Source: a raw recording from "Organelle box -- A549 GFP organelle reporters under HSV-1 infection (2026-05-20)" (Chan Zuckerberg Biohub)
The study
Live A549 human lung adenocarcinoma cells, each well carrying one GFP-tagged organelle marker (eight markers in all), are filmed uninfected or after adding mCherry-tagged herpes simplex virus 1 (HSV-1) at MOI 3.

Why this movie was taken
It is one field of many in a systematic imaging collection, not chosen for what it shows, and may be uneventful. This is infected well C5 (16 fields); uninfected well D5 (9 fields) is the control for the same marker. Four panels of one field: top left, GFP-RAB11A (recycling endosomes), the archive's maximum projection, which may not span the cells' whole depth; top right, label-free phase reconstructed from brightfield, one plane; bottom left, viral mCherry, which fills infected cells, one plane; bottom right, Hoechst (DNA), one plane. Spinning-disk confocal, 0.349 µm per pixel. Only 8 frames, at 0, 3, 6, 9, 12, 15, 18 and 21 h after virus addition, so cells can move, divide or detach unseen between frames. Fluorescence has fixed contrast and gamma 0.7; the brightest parts can saturate. Bleaching, drift and focus are not corrected. Fields of one well may overlap and are not independent replicates.

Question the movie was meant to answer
Do the RAB11A signal, cell shape, nuclear DNA stain and viral mCherry change over 21 h after virus addition, and if so, when and in which cells?

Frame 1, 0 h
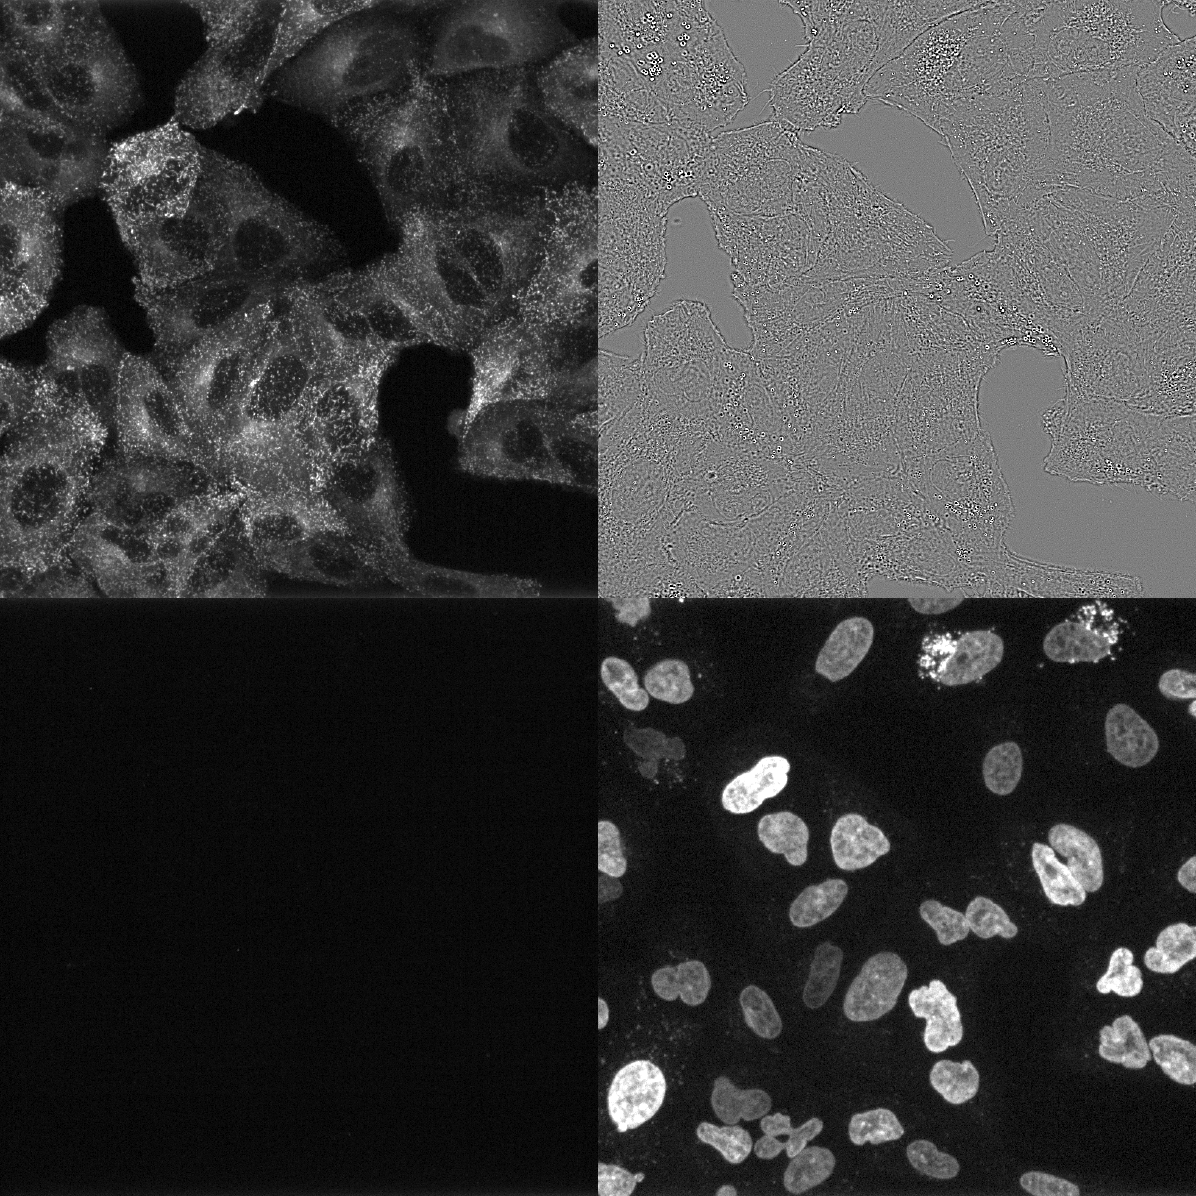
These A549 cells form a flat, nearly continuous epithelial sheet with a few open gaps, and they are at the starting line of infection. RAB11A is a small GTPase on recycling endosomes, which return internalised receptors and membrane to the cell surface. It cycles between membranes and cytosol, so GFP-RAB11A appears as fine puncta over a diffuse haze. Here the puncta are scattered through the cytoplasm, with denser perinuclear or peripheral patches in some cells, and cells differ widely in brightness, probably through unequal expression of the tagged protein.

From other work, HSV-1 delivers its genome to the nucleus, replicates DNA there in compartments that displace host chromatin, and wraps its capsids in cytoplasmic membranes, to which endocytic recycling may contribute. The experiment asks whether RAB11A, nuclei and cell shape change as viral mCherry appears.

No cell yet makes detectable mCherry, as expected before viral gene expression. The cells are spread and adherent, and their nuclei are in interphase with textured chromatin. Many nuclei are already lobed, and one cell has what looks like a fragmented or multilobed nucleus, so these shapes cannot later be credited to the virus. Two cells also hold Hoechst-bright granules beside the nucleus, matching granular phase clusters; these are probably dye-accumulating lysosomal or lamellar-body-like vesicles.

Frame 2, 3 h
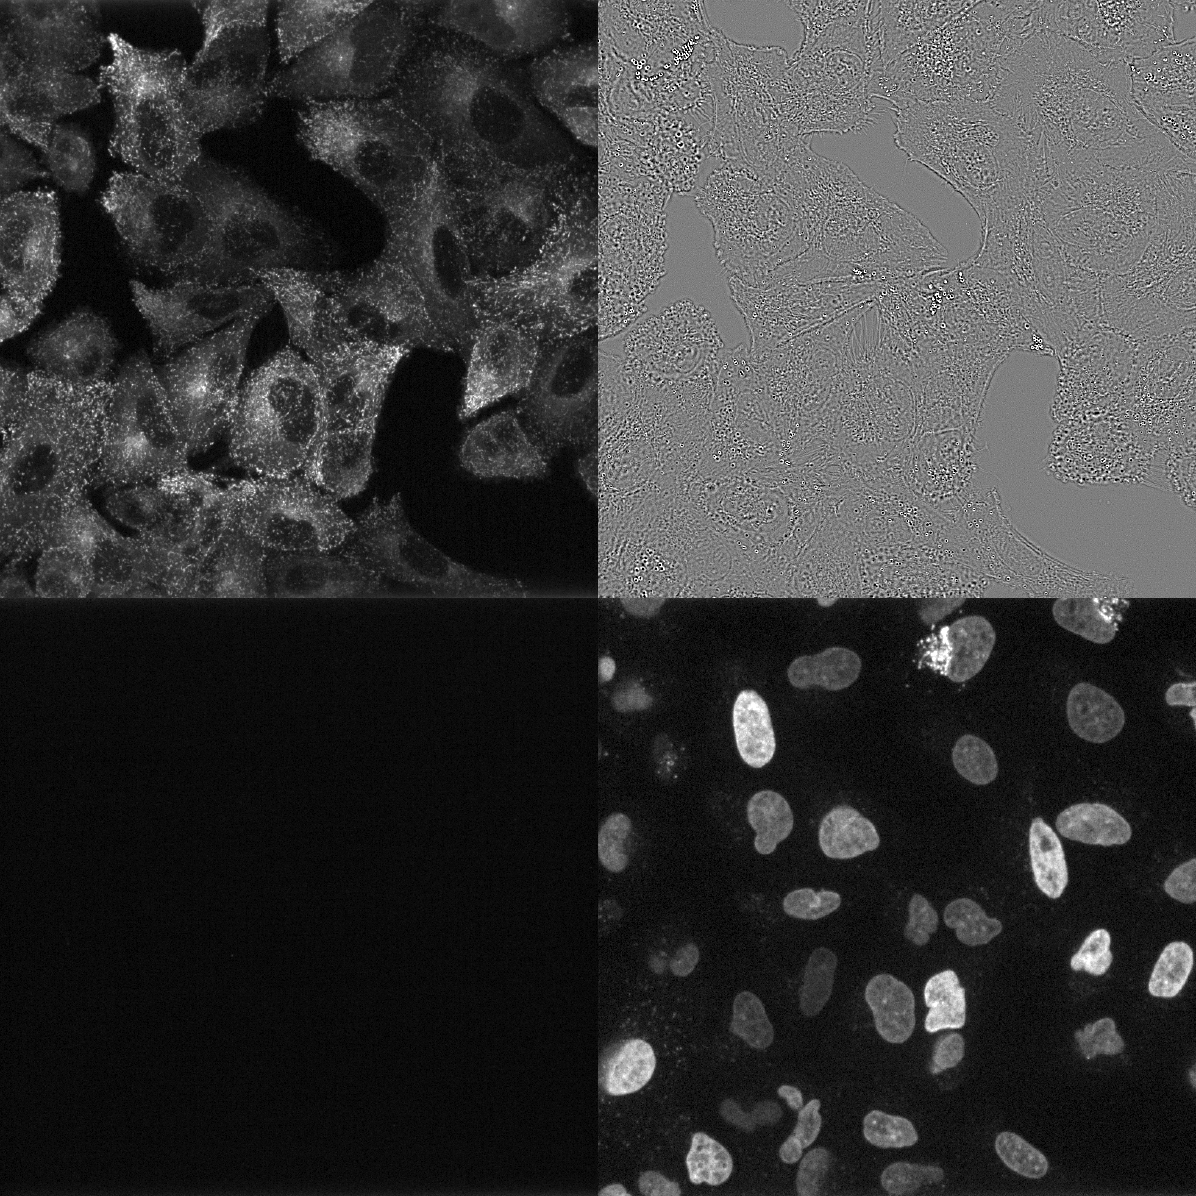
The cells are still in the pre-reporter phase: no viral mCherry is detectable at 3 h. This does not mean they are uninfected. From other work, HSV-1 can enter and begin immediate-early transcription by now, while a fluorescent protein needs more time to accumulate and mature.

The sheet is reorganising. One RAB11A-bright cell has migrated along the gap, its nucleus moving about 19 µm, two thirds of a nuclear length, and its indented nucleus has become a smoother oval. An overlapping pair of nuclei has moved apart. Narrow clefts now separate some central cells, and a cell bordering the lower gap has drawn into a more compact, granular shape. Motility alone would do some of this, but cell cover has slipped from 83 to 81% of the field, while in three uninfected fields it rose by 4 to 10 points, so weakening contacts or early contraction are likely.

RAB11A remains mostly scattered puncta, with juxtanuclear patches clearer in a few cells, probably recycling compartments near the centrosome. Nuclei keep textured interphase chromatin. Their stain has fallen to about two thirds, against about four fifths in uninfected cells, so bleaching or dye loss explains much of the dimming and focus may add the rest.

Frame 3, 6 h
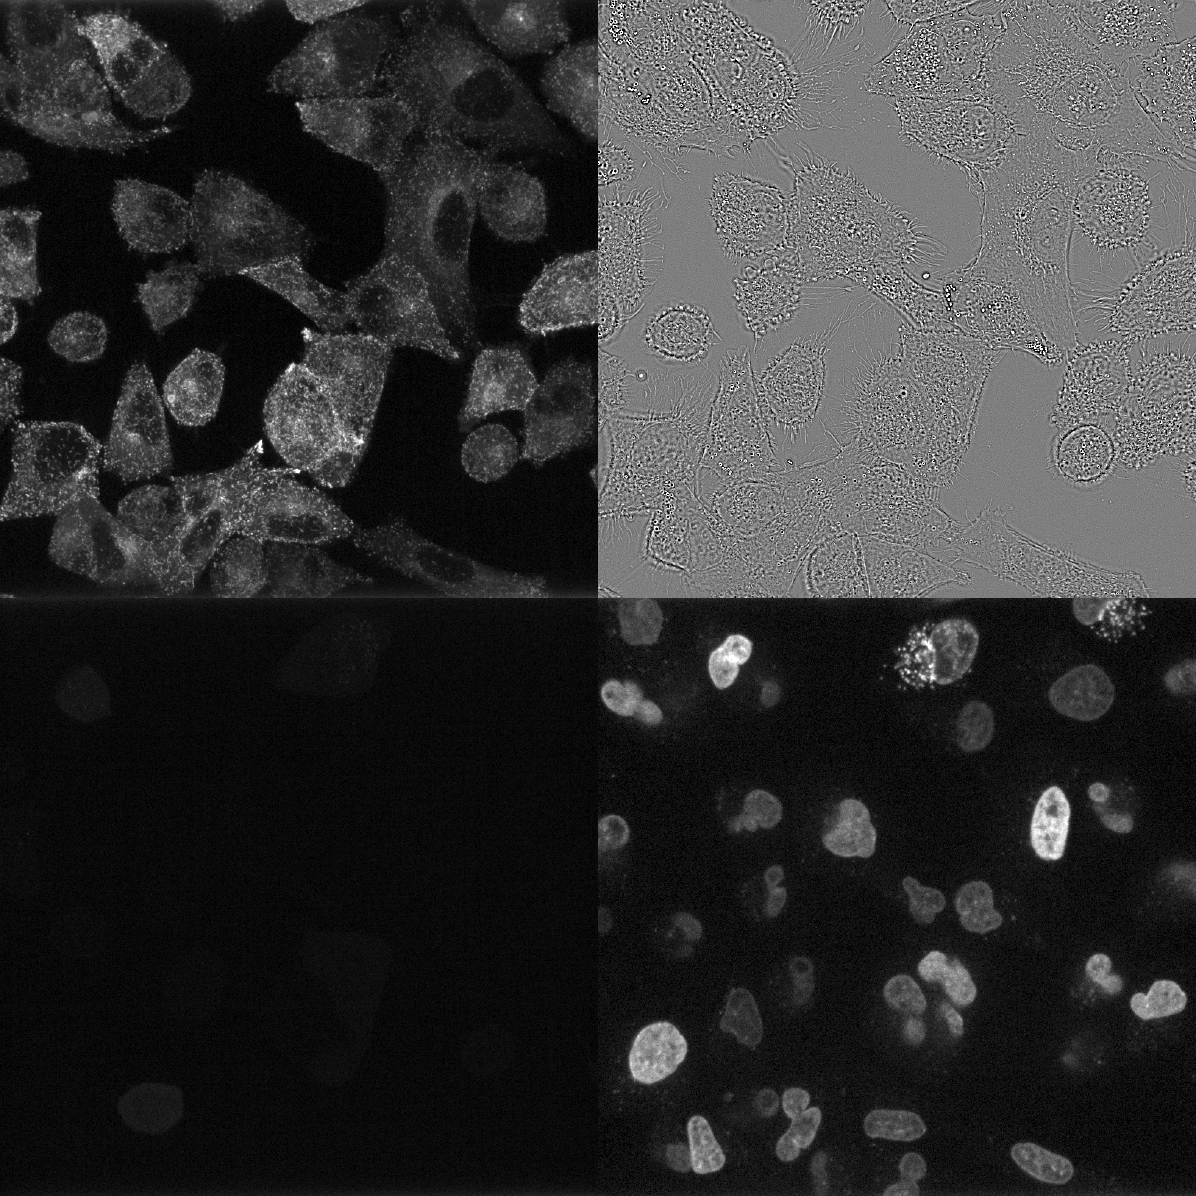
The epithelial sheet is coming apart as its cells contract. Gaps have widened around nearly every cell, many bodies have shrunk or rounded, and retraction fibres still tether their margins; cell cover has dropped from 81 to 61% of the field in 3 h. Uninfected cells of the neighbouring well do the opposite over the same hours, spreading into their gaps, so the contraction belongs to the infected well rather than to ordinary motility or imaging. HSV-1-infected cells are known to round, and viral proteins act at focal adhesions (PMC5215335).

Viral mCherry is just detectable in a few cells, including one with Hoechst-bright granules. That cell's nucleus now has a coarse chromatin network around darker areas, possibly early replication compartments. Most contracted cells lack clear mCherry, so rounding either precedes detectable reporter or does not require it.

Many nuclei have become lobed or pinched, probably folding as their cells lose spread tension; a still-spread cell keeps its smooth oval nucleus. Some nuclei blur as they leave the focal plane, so dimness is not DNA loss. RAB11A remains punctate, though juxtanuclear patches are less distinct and some cells carry bright edge clusters, perhaps membrane gathered by retraction.

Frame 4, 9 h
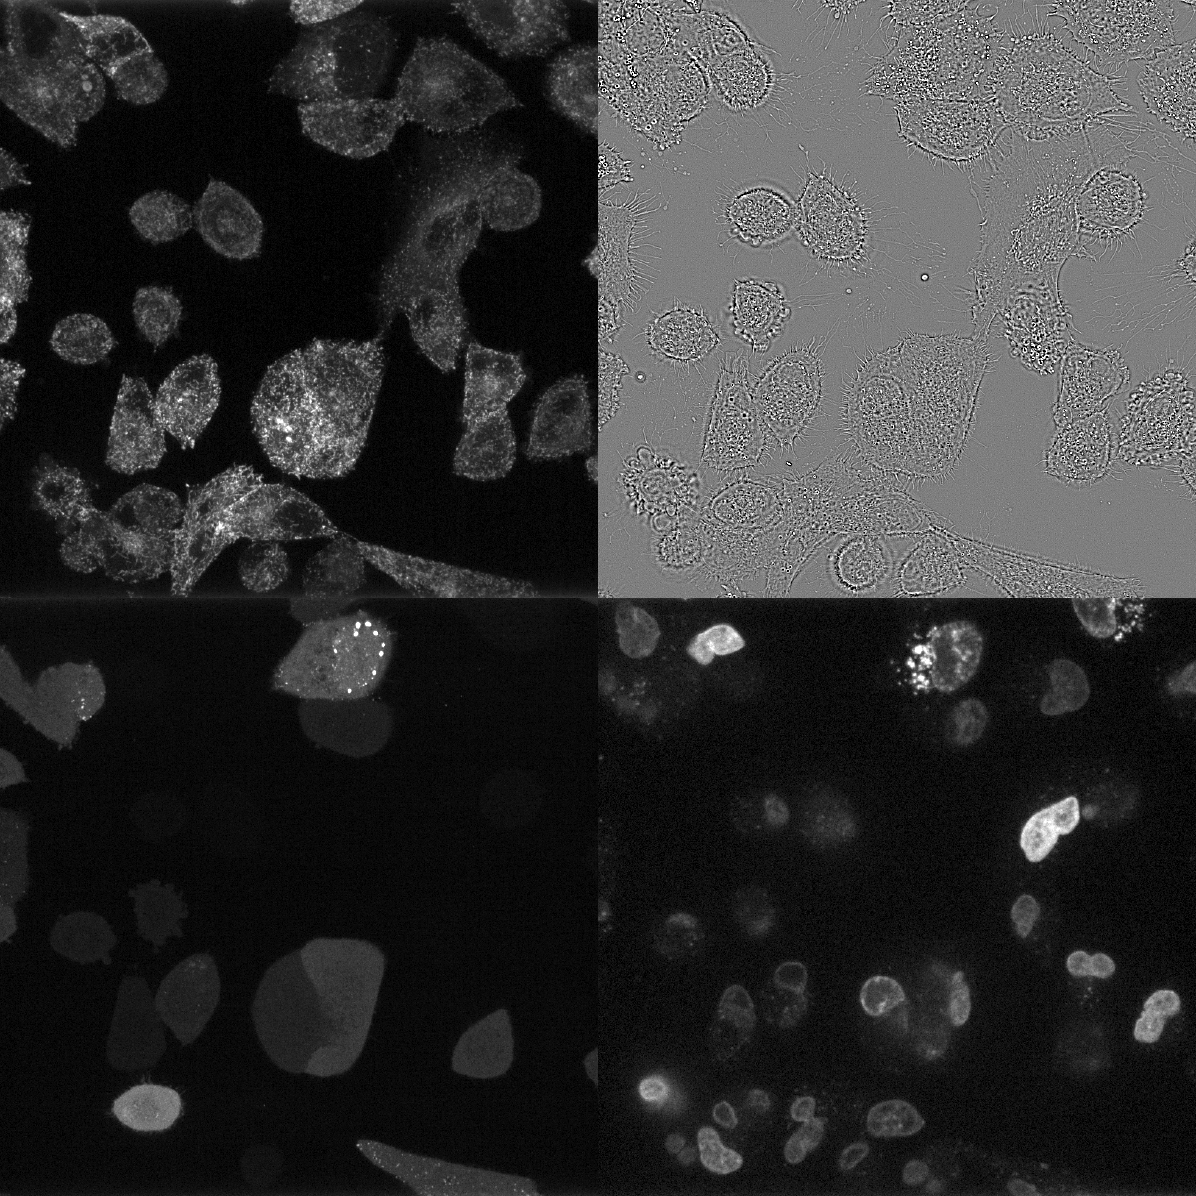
The infected cells have moved from barely detectable to strong viral expression: mCherry now fills many of them, at very different levels, probably reflecting unequal genome dose or timing. In one tightly apposed pair a sharp, twofold step in mCherry between partners argues against fusion. The cell with Hoechst-bright granules has gained mCherry puncta along the opposite side of its nucleus, perhaps clustered viral protein, though the tag is unknown.

Chromatin in the dimmer partner of that pair has thinned into a peripheral ring, consistent with replication compartments displacing it.

Contraction continues, with cell cover falling from 61 to 46% of the field, but still does not track mCherry: two compact cells are barely positive, while a positive cell stays spindle-shaped. A blebbing cell without detectable mCherry has a small, bright nucleus where a large oval one lay; this could be early death or only strong cortical contraction pulling the nucleus in.

RAB11A remains punctate. The pair's bright edge clusters are gone and coarser internal clusters occupy its dimmer partner, perhaps gathered recycling membrane; other infected cells show no uniform redistribution.

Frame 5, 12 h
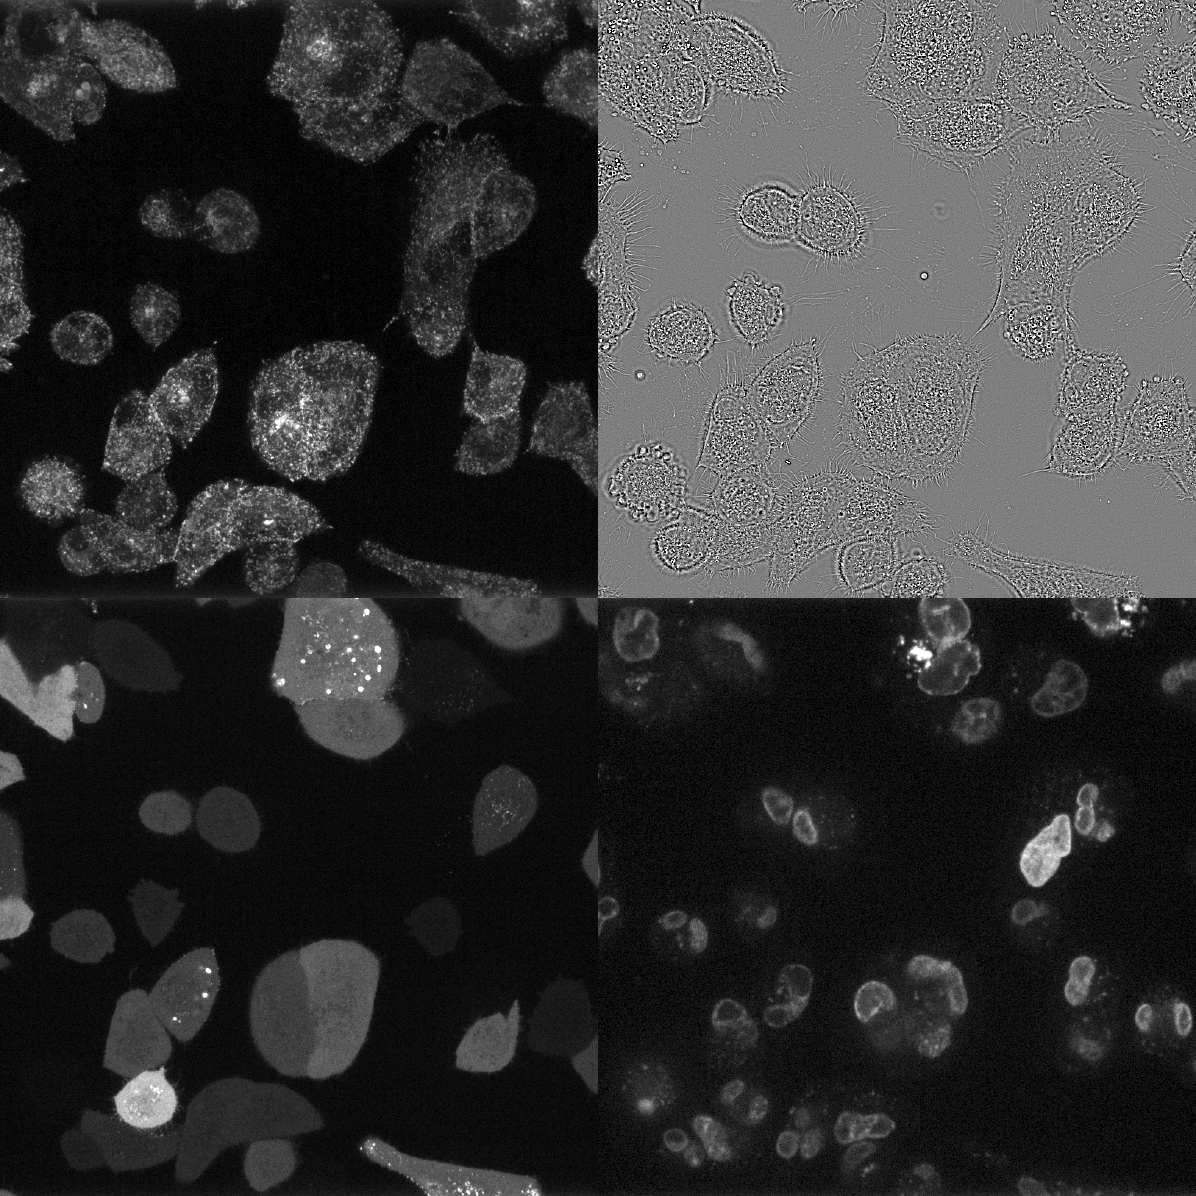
The infection has spread in detectable form to most of the field. The rounded pair that was barely positive at 9 h now clearly makes mCherry, so in these cells rounding preceded strong reporter expression. Earlier positive cells have mostly brightened, and bright puncta have grown or multiplied in several, possibly viral protein assemblies or vesicles. Contraction has stopped: cell cover stays near 45%.

Many infected nuclei now have thin chromatin rims around darker interiors, often in several lobes, consistent with replication compartments displacing host DNA. A spread cell without clear mCherry keeps a bright, filled nucleus, while its positive neighbour has small, rimmed lobes.

The cell with Hoechst-bright granules has enlarged and now appears to hold two nuclei or lobes in evenly filled cytoplasm. It may have fused with the dimmer cell above, but overlap or lobing is possible. The other pair keeps its mCherry boundary, though the step has narrowed to about 1.5-fold.

RAB11A stays punctate, with juxtanuclear clusters in some infected cells. It also draws a line along some contacts, notably between the spread cell and its positive neighbour, perhaps recycling membrane delivered there or overlapping edges. The blebbing cell still blebs, but its mCherry is now just detectable, so it is infected and still expressing protein.

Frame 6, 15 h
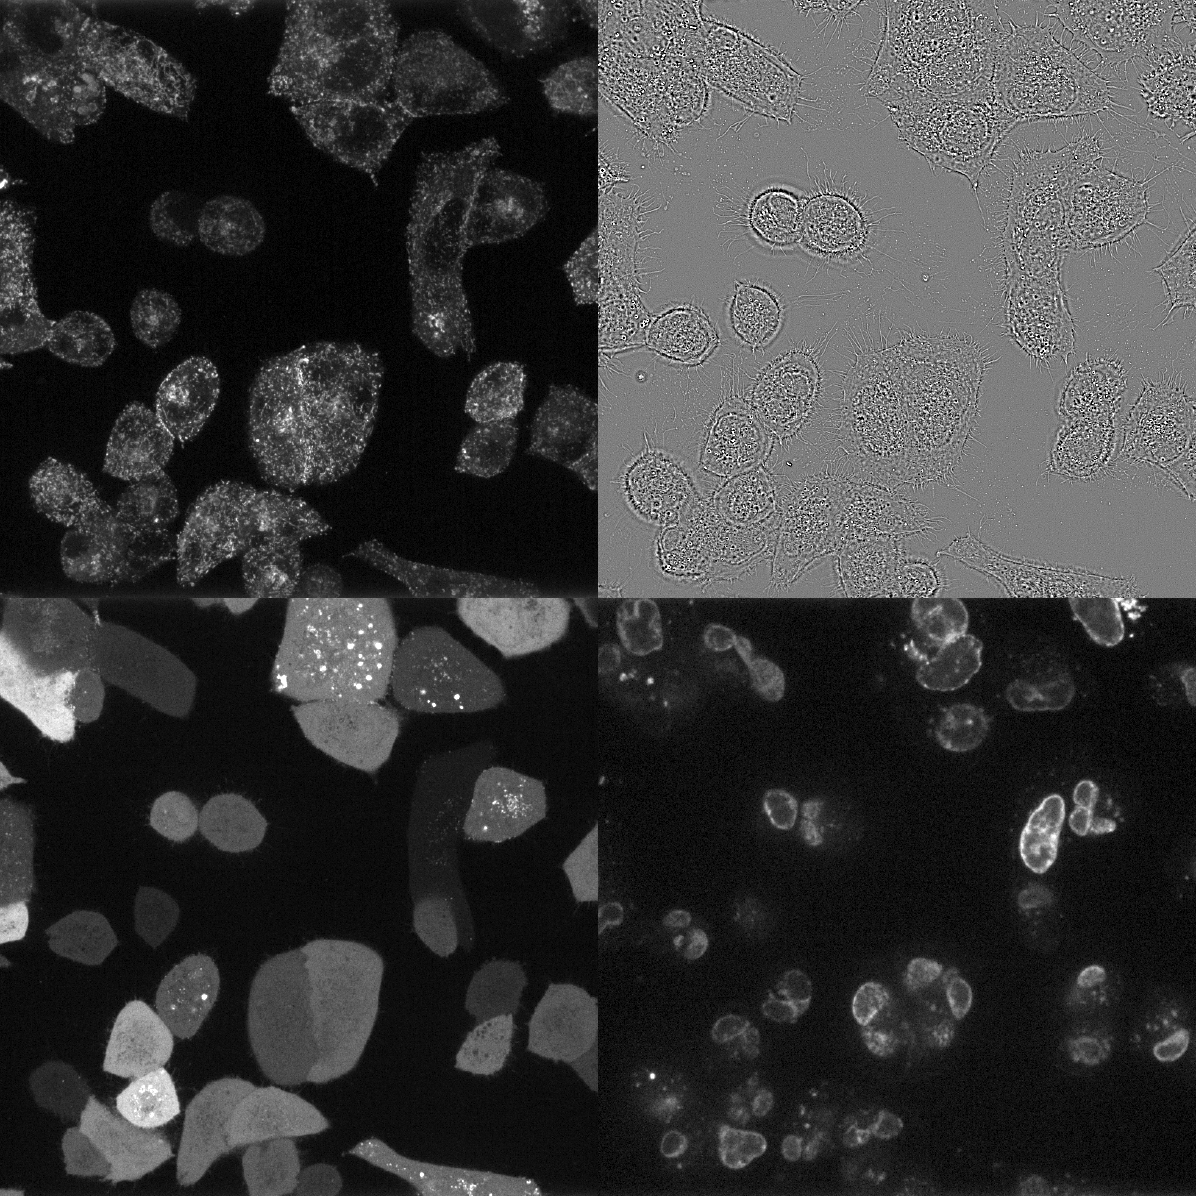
The infection has now reached the cells that lagged. The spread cell that kept a filled nucleus at 12 h makes faint mCherry, and its chromatin has cleared into a rim around darker areas, consistent with growing replication compartments. It was late rather than spared, and its nucleus changed while mCherry was still weak. The neighbour of the Hoechst-granule cell has brightened and gained large mCherry puncta, while one strongly positive cell contains mCherry-excluding holes, probably vacuoles.

The blebbing cell with barely detectable mCherry at 12 h has lost its blebs and brightened about ninefold, so its blebbing was reversible cortical contraction rather than death. Another blebbing cell has also smoothed, and cell cover remains flat.

RAB11A contact lines have become clearer and now include the boundary of the pair with the mCherry step, whose juxtanuclear cluster is less compact. Recycling endosomes may be delivering membrane or viral glycoproteins there, although overlapping edges in the projection could contribute. Compact juxtanuclear clusters have sharpened in other cells, including the late cell's neighbour and the cell at its lower end. One elongated cell shows thread-like RAB11A, possibly tubular endosomes.

